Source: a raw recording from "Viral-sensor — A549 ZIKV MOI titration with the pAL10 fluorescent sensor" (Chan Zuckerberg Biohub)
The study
Live A549 human lung adenocarcinoma cells carrying the pAL10 fluorescent Zika-virus sensor were filmed on a Dragonfly confocal, uninfected or with Zika virus at MOI 0.2, 1 or 5 (one well and 16 fields each).

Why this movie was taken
It is one field of the MOI 0.2 well, the lowest dose, in a titration made for a viral-sensor time-lapse effort; it was not chosen for what it shows. Left: sensor fluorescence (white). Right: label-free phase of the same field, one plane. From general knowledge, not the record, such flavivirus sensors are anchored in the endoplasmic reticulum and move to the nucleus once cut by the viral protease. 100 frames, 30 min apart, 0 to 49.5 h after the first frame; time since infection is not recorded. 0.412 µm per pixel. Fluorescence is a projection that may not span the whole cell depth, shown with gamma 0.7 and fixed contrast; the brightest parts can saturate. Bleaching, drift and focus are uncorrected. Fields of one well may overlap.

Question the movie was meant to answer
Does the sensor's brightness or location change in cells exposed to Zika virus at MOI 0.2, in which cells and when, and does cell appearance in phase change?

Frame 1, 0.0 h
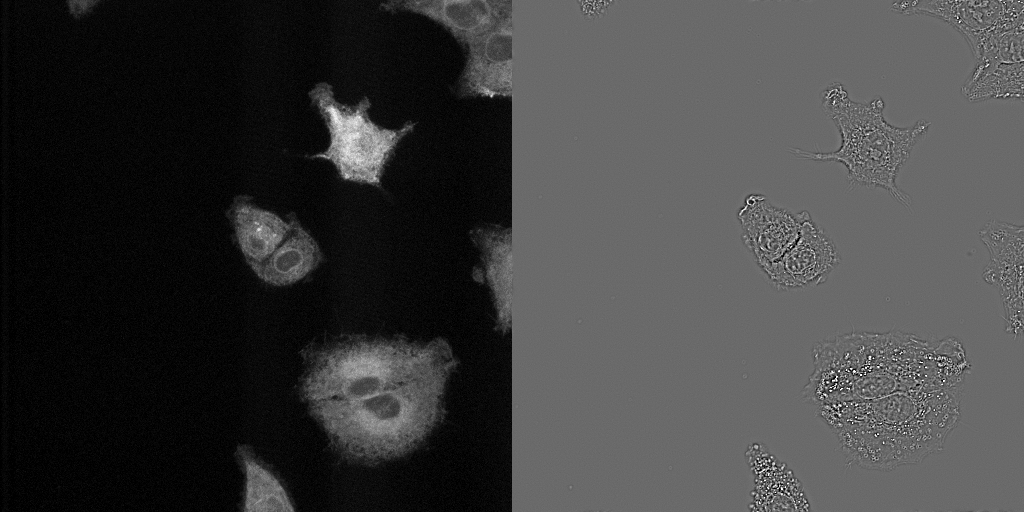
These A549 lung epithelial cells each carry pAL10, a reporter that waits for Zika virus's protease. Sensors of this type are generally tethered to the endoplasmic reticulum (ER), where flaviviruses translate and cleave their polyprotein and replicate their RNA. The viral NS2B-NS3 protease cuts the tether and the freed fluorescent part enters the nucleus, so a nucleus that fills with signal would report active viral translation inside that cell. At MOI 0.2, about one infectious particle per five cells, most cells should escape the first round, and later conversions could come from virus released by neighbours.

At the start the sensor looks largely uncut. In the small touching pair and the large spread pair it fills a reticular cytoplasm and leaves the nuclei dark, and one cell of the small pair has a bright nuclear rim, as expected for the nuclear envelope, which is continuous with the ER. Its partner holds a few bright puncta near the nucleus, possibly sensor aggregates or packed membrane. The star-shaped cell is brightest and its nucleus stands out poorly; higher expression or overlying cytoplasm in the projection could explain that, so it is not evidence of cleavage. In phase, cells are attached and spread, some rich in granules, with no obvious cell death.

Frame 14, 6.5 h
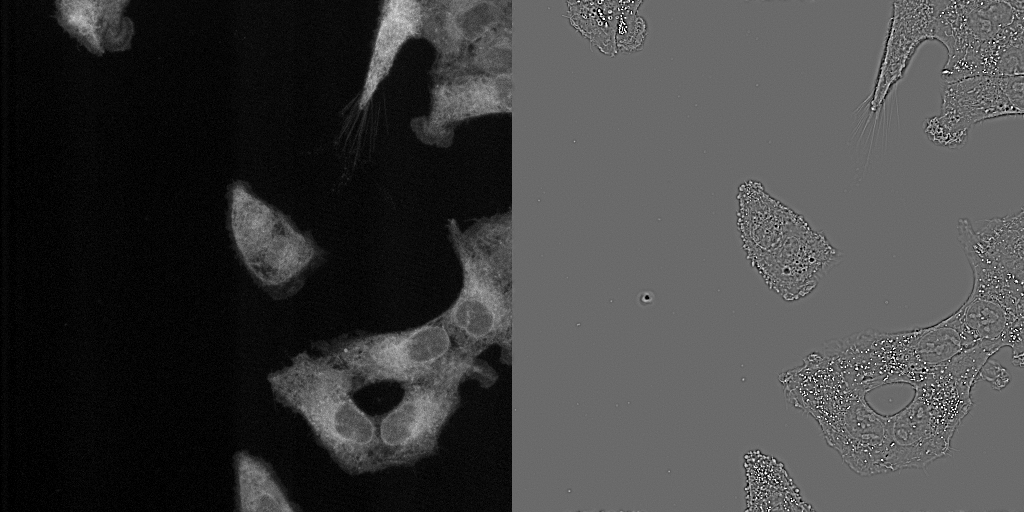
The cells spend these hours dividing and migrating, with no clear sensor conversion. Both cells of the large pair divide, so the four-cell ring is two pairs of sisters. The lower cell rounds up by 1 h, when its sensor surrounds a dark interior, probably chromosomes excluding ER, and two flatter cells occupy its place by 2 h. The upper cell becomes two rounded bodies held by retraction fibres at 2.5 h, and these have spread again as two cells by 3 h. The ring meets the right-hand neighbour by about 4.5 h, and its cells then spread inward and shrink the gap between them.

The star-shaped cell shows a darker nucleus from 1 h, supporting cytoplasmic overlap at the start. It stretches toward the upper group, reaches it by 2 h and draws in its rear, leaving retraction fibres, thin adherent membrane tethers, by 6.5 h.

Nuclei in the ring keep rims but contrast less with the cytoplasm, and those of the small pair nearly match it. Early cleavage is possible, but shape and focus changes could explain this. The small pair's early puncta have gone, so they were not a lasting response.

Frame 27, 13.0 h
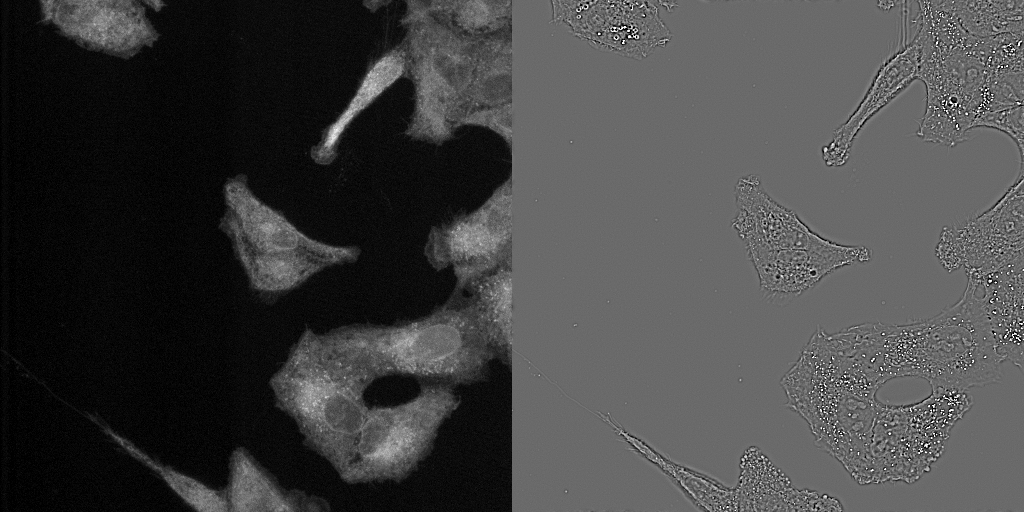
The star-shaped cell divides, and no cell yet shows clear sensor release into its nucleus. Its tail re-extends at 8.5–9 h and withdraws by 10 h, leaving fibres and sensor-positive specks, probably membrane torn off where it adhered. The bright cell then pulls in and rounds at the upper edge at 11 h, ringed by retraction fibres. By 11.5–12 h one bright cell crawls back out as a spindle, and the adjoining field of this well shows a second bright cell stretching the opposite way from the same spot. These are almost certainly its two daughters. Another spindle cell enters from the left by 10 h and touches the bottom cell by 13 h, trailing a long tether.

The ring nearly seals its gap by 7.5–8.5 h, but its cells then pull apart and the gap has reopened by 10 h, so that inward spreading was a reversible rearrangement.

From about 10 h, several ring cells and their right-hand neighbours gain grainy, perinuclear sensor that obscures some nuclei. The ring's upper-right nucleus loses its darkness by 12.5–13 h. Virus-induced ER remodelling or early cleavage is possible, but cell thickening or focus could look similar. The lower-left ring nucleus stays dark, and the small pair's nuclei show no progressive filling, which weakens the case for early cleavage there.

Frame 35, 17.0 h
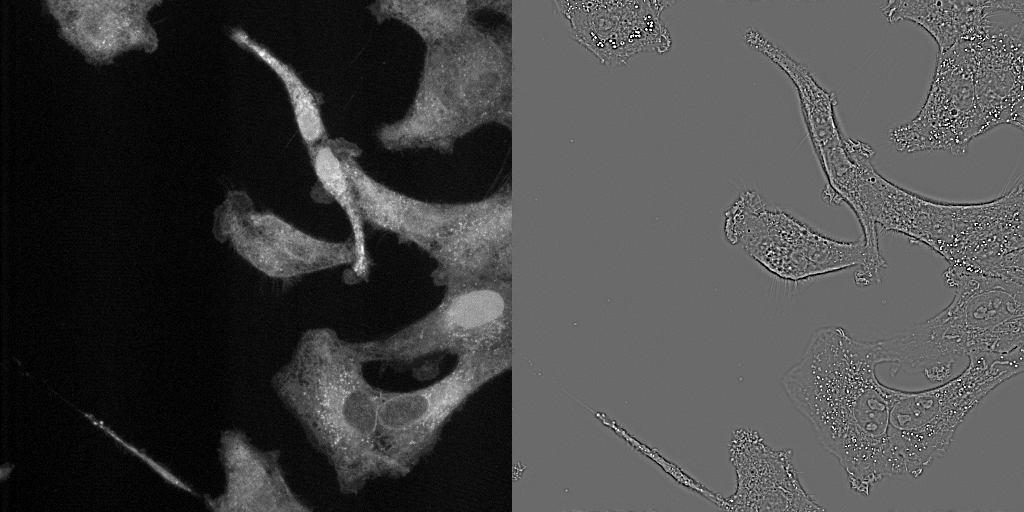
The ring's upper-right cell now releases sensor into its nucleus, the first convincing sign of Zika protease activity here. Its nucleus only matches the bright cytoplasm beside it at 13 h, stands above it by 14.5 h and brightens steadily to 17 h, while the surrounding cytoplasm dims and keeps scattered puncta. That opposite change fits cut sensor leaving ER membranes better than focus or thickness would. With hindsight, the faint nuclear signal at 12.5–13 h was probably the onset. The two lower ring cells keep dark, rimmed nuclei despite touching it, so the response is specific to this cell. It stays attached with visible nucleoli in phase, so protease activity precedes any obvious damage.

The star-shaped cell's second daughter re-enters by 13.5 h as another spindle, meets its sister by 15 h, and the two stretch end to end. Their nuclei slightly outshine the cytoplasm by 16.5–17 h, possibly early cleavage, though these narrow, bright cells are harder to judge. The right-hand neighbour extends a lamellipodium and reaches them by 17 h.

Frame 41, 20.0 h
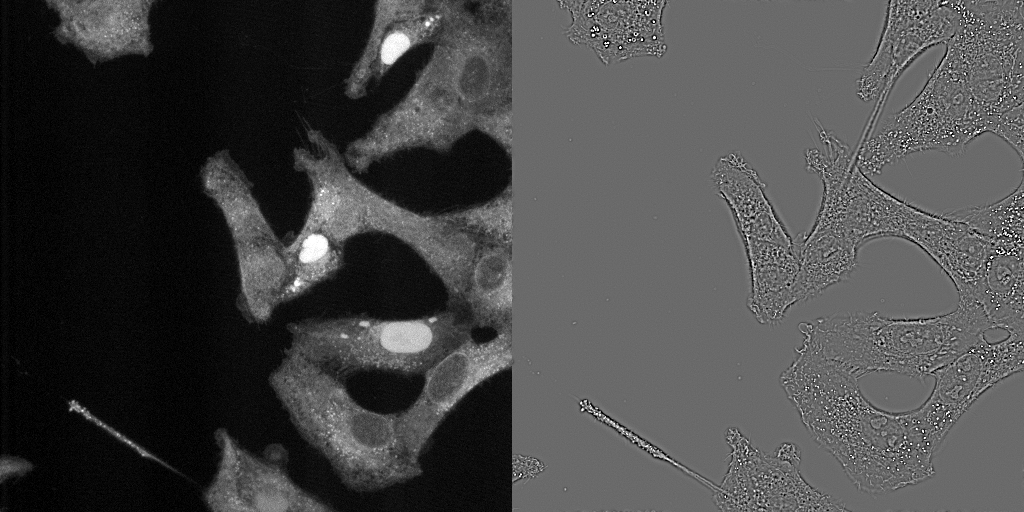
Both spindle cells now clearly release sensor into their nuclei, which confirms the earlier suspicion and brings the convincing responders to three. Their nuclei only slightly exceed the cytoplasm at 17 h, then brighten steadily to 20 h while the cell bodies dim, except for bright clumps toward the cell ends. They outshine the first responder's nucleus, probably because these cells held more sensor to begin with, not necessarily because they contain more protease. The two are sisters born about 11–12 h and convert almost in step, so they may represent one infection, already present in their mother or acquired by both soon after division, and not two independent hits. A fourth nucleus, in the bottom cell, faintly exceeds its cytoplasm from about 19 h.

Protease activity does not stop the responders moving: the spindle cells part by 18 h, and one crawls to the upper group, trailing a thin tether in phase. The lower one's nucleus looks creased by 19.5–20 h, perhaps from squeezing or virus-driven membrane crowding.

The ring responder spreads leftward, and its cytoplasm gathers several compact bright bodies by 19–20 h, possibly sensor aggregates or reorganised ER. The two lower ring nuclei stay dark as they separate, so contact has not yet produced a detectable response.

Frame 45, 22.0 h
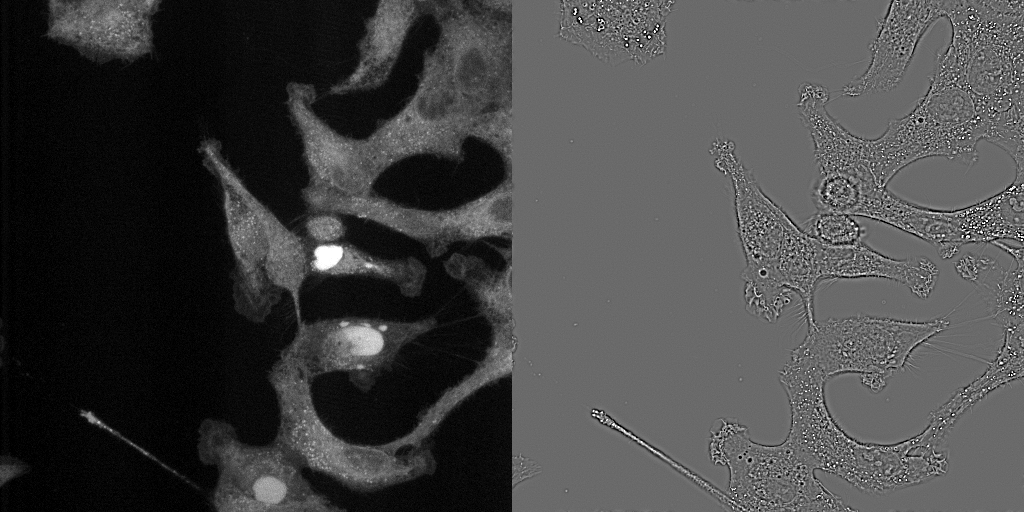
The cell at the lower edge becomes the fourth responder: its nucleus, only faintly above the cytoplasm at 19–20 h, stands out by 20.5–21 h and brightens to 22 h, the same gradual course as the earlier three.

In the ring responder the nucleus fills evenly until 21 h. Grainy sensor beside it then appears to indent it from 21.5 h, while bright bodies gather around it. In other Zika-infected cells, ER clusters grow, merge and converge beside the nucleus as replication compartments (PMC10754076), so this is possibly a similar compartment pressing on the nucleus, though squeezing by migration could contribute. The cell also pulls away from its right-hand neighbour, leaving retraction fibres. The lower spindle cell keeps its bright, folded nucleus yet extends a lamellipodium. The upper one crawls out of view; its signal has not reversed.

Two rounded bodies appear beside the lower spindle cell at 22 h, where a cell with a dark nucleus lay at 21.5 h. They may be division daughters or rounding cells, and one frame cannot separate these. The lower ring cells still show no convincing release.

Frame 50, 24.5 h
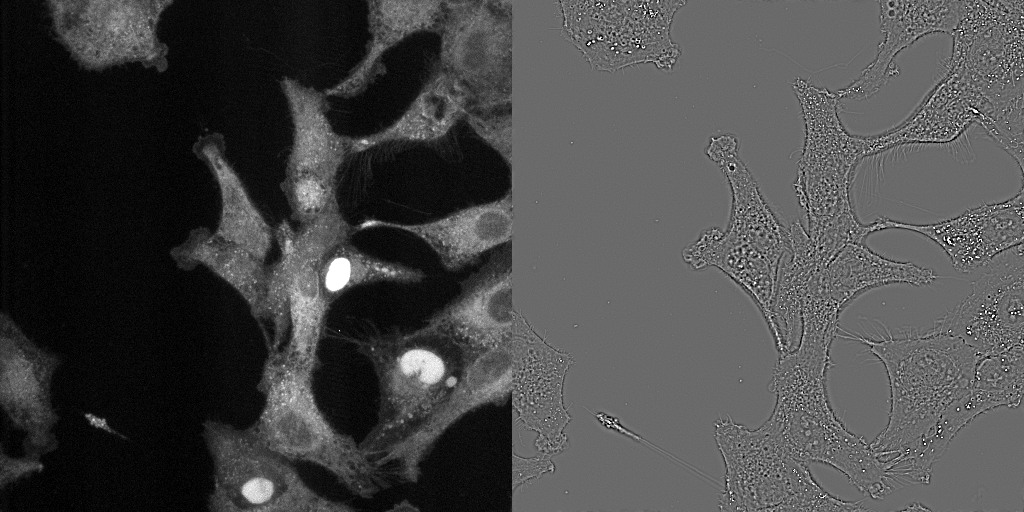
The viral response deepens in cells already converted, and no new cell clearly releases sensor into its nucleus. The ring responder's nucleus becomes increasingly kidney-shaped, curving around a grainy perinuclear zone. This persists as the cell spreads and moves to its right-hand neighbours, which strengthens the idea of an ER-derived replication compartment pressing on the nucleus. The bright bodies beside it become fewer by 24.5 h, perhaps by merging. In the lower spindle cell the folded nucleus instead smooths to an oval by 24 h, so its crease was probably transient squeezing; its process shortens and re-extends, so the cell still moves.

The two rounded bodies flatten by 22.5–23 h and respread, one stretching down to the lower ring cell, which supports division daughters over dying cells. The lower daughter's nucleus is darker than its cytoplasm at 24.5 h; the upper one has a bright, grainy patch, possibly clustered ER rather than nuclear release.

The bottom responder keeps its nuclear signal as its tether thins. The lower ring nucleus stays dark, and phase shows no obvious death.

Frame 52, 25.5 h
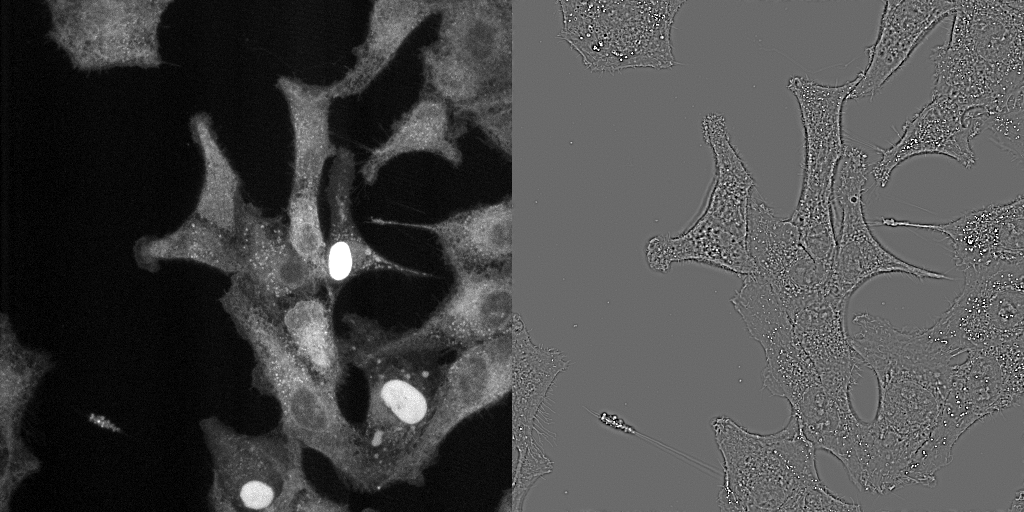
The ring responder's nucleus loses its deep notch: it is still kidney-shaped at 25 h but a smooth oval at 25.5 h, as the cell spreads back toward the lower ring cell and touches it. Its nuclear sensor stays bright, so only nuclear shape has relaxed. This rapid recovery weakens my earlier view that a stable replication compartment was bending the nucleus; traction, movable perinuclear membrane or nuclear rotation could contribute. Several compact sensor bodies remain in its dim cytoplasm.

No new cell clearly releases sensor. As the two presumed daughters separate, each shows a rimmed nucleus no brighter than the ER-rich cytoplasm beside it, so the upper one's bright patch was probably clustered ER. Between them, a dimmer cell with puncta has a dark nucleus despite lying next to the spindle responder.

That responder pushes out a long, faint process by 25.5 h while its older one thins, so it is still repolarising. The upper-right neighbour pulls in over many retraction fibres, with dark patches inside at 24.5 h, and is compact at 25 h before respreading. This fits mitotic rounding or strong contraction better than death, though I cannot resolve two daughters.

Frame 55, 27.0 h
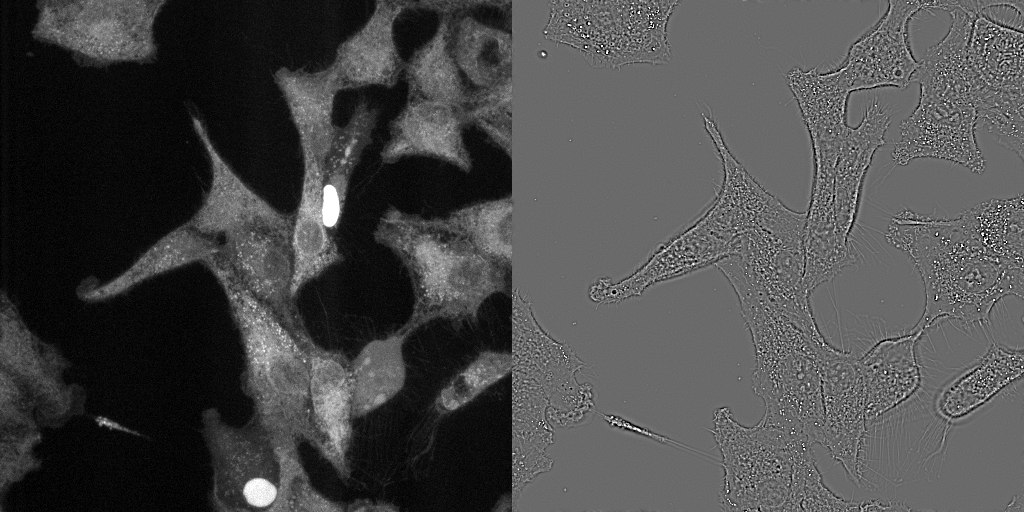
The ring responder abruptly loses its nuclear compartment. Its nucleus becomes rounder but stays full of cut sensor through 26.5 h. By 27 h the cell has contracted into a compact body, leaving many retraction fibres, and signal fills it evenly at a level far below the former nucleus. Cleavage is irreversible, so the freed sensor has probably mixed into the cytoplasm as the nuclear envelope opened. Entry into mitosis fits the rounding and even mixing; nuclear rupture in early cell death is the main alternative, and one frame cannot separate them. The compact bright bodies persist, so they are not simply freely diffusing sensor.

Its lower-right neighbour also contracts and detaches by 27 h, its nucleus replaced by dark patches in bright sensor, probably chromosomes excluding ER as this cell too enters mitosis; vacuoles are less likely. It shows no nuclear release. The spindle responder withdraws its side process after 26.5 h and narrows, its nucleus elongating with it but retaining sensor, so that envelope remains intact. The bottom responder is unchanged, and the presumed daughters, now moving downward, keep rimmed, unfilled nuclei.

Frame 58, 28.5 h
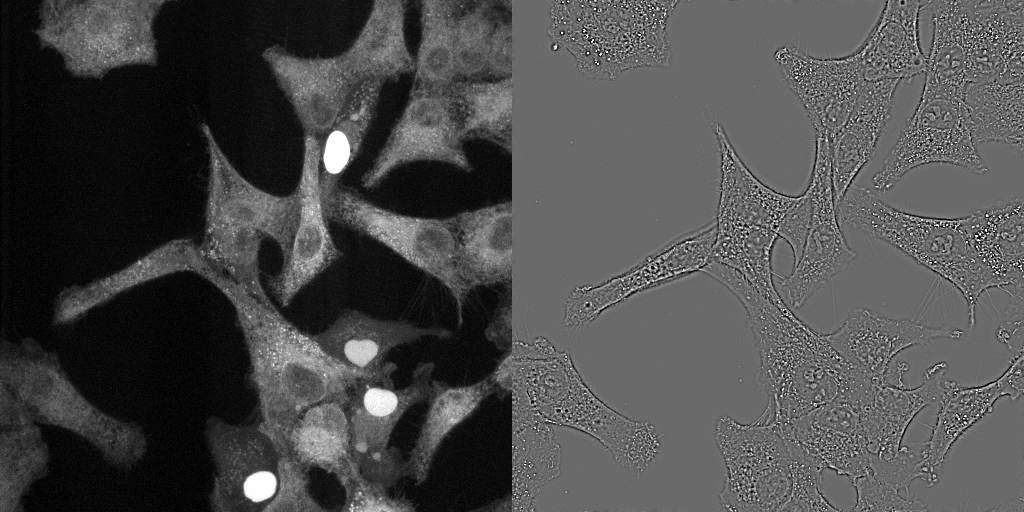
The ring responder has divided, which settles the 27 h question in favour of mitosis over death. It is a rounded, detached-looking body with evenly mixed sensor at 27.5 h, and by 28 h two spreading daughters lie in its place, each with a small nucleus already brighter than its cytoplasm. By 28.5 h both nuclei are larger and far brighter while the cytoplasm has dimmed, so the rebuilt envelopes are importing the inherited, already cut sensor. This refilling takes about an hour, against several hours at first conversion, which suggests that protease cutting, not nuclear import, set the earlier pace. These are two inherited signals, not new infections. The compact bodies show clearly only in the lower daughter, so they may have been inherited unequally.

The lower-right neighbour rounds up fully at 27.5 h, and at 28–28.5 h two spreading bodies still joined by a bridge take its place, one at the field edge, so it very probably divided too. Neither concentrates sensor in a nucleus, a useful contrast with the responder's daughters. The spindle responder keeps its filled nucleus as it moves upward, and neighbouring nuclei stay dark.

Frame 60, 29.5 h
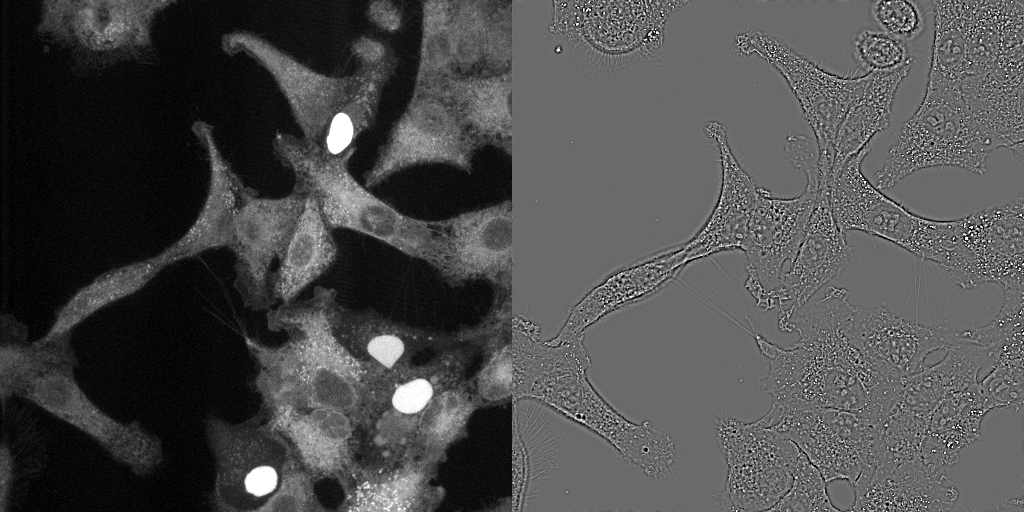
The two daughters of the ring responder settle back into interphase, spreading flat while their nuclei hold the inherited cut sensor. The lower nucleus enlarges and the upper one loses its heart-shaped notch, yet the upper stays clearly dimmer. That gap suggests unequal inheritance or import rather than different new infections. No further cell releases sensor: the lower ring cell, now pressed against these daughters, keeps a dark nucleus beside punctate perinuclear sensor.

Uninfected-looking cells keep cycling. At the upper edge a spread cell rounds to an oval by 29 h and is replaced by two rounded, dim bodies at 29.5 h, probably newly separated daughters. The cell at the upper left also contracts to a circular outline ringed by retraction fibres, possibly entering mitosis.

The lower ring cell's long arm thins to a strand by 29 h and breaks free, and the cell recoils, then extends a new protrusion toward the upper cells. The right-hand neighbour similarly drops its tail as its front advances leftward, so traction is still reshaping these contacts.

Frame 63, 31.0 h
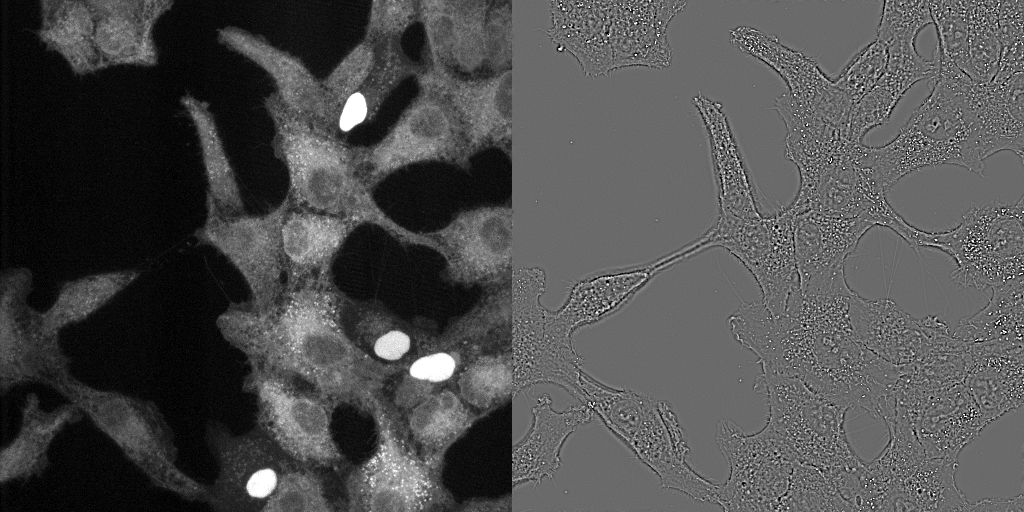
Protease activity stays confined to the cells already converted, while their neighbours keep dividing and closing gaps. The four nuclei holding cut sensor stay filled. The upper daughter of the ring responder rounds off its pointed nucleus by 30.5 h but remains dimmer than its sister, so the unequal signal persists after mitosis. The lower ring cell still has a dark nucleus with puncta above it, despite lying against these daughters. The small cell above it has a rimmed nucleus that blends more with its cytoplasm at 31 h, too slight a change to call cleavage.

The contracted upper-left cell has become two respreading cells by 30 h, supporting mitosis. The two rounded bodies at the upper edge also flatten, as expected of daughters rather than dying cells.

The lower ring cell and the upper group spread together, joining by 30.5–31 h. The long left-hand bridge thins to a sensor-poor strand from 30 h as the cell bodies pull apart, and the lower-left cell extends to the bottom responder. These contacts might favour spread, but no transmission is visible.

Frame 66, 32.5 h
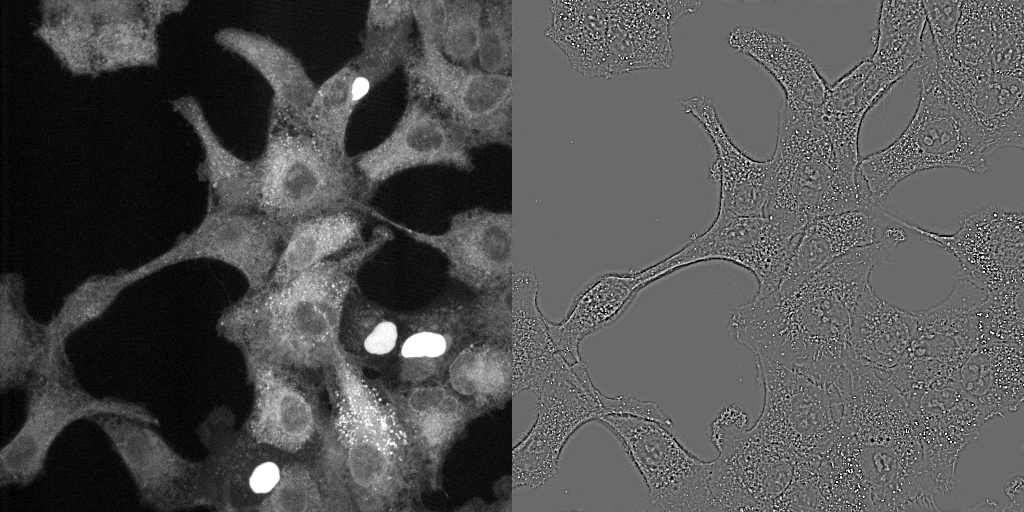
The upper spindle responder's nucleus abruptly becomes smaller, but its cell has not clearly died. The nucleus is a smooth oval at 31.5 h, a narrow, irregular body at 32 h and a compact one at 32.5 h, pressed beside a neighbour's rimmed nucleus. Squeezing as the cell moves upward is likely, since a similar deformation reversed earlier; chromatin condensation in early death remains possible. The cut sensor stays concentrated with no obvious spill, so the envelope is probably intact.

The other responders keep filled nuclei, the upper daughter's still dimmer. The bottom responder pushes out a ruffled lobe by 32.5 h, dim in sensor like the rest of its depleted cytoplasm.

No new cell converts. The lower ring cell extends a narrow arm along the small cell above it, and its dark nucleus gains a bright line, probably an envelope fold. Below it, a puncta-rich cell stretches upward as the gap closes, its nucleus unfilled, so puncta alone do not mark cleavage. The thin left-hand bridge refills with sensor-bearing cytoplasm from 31.5 h, showing that its thinning was reversible.

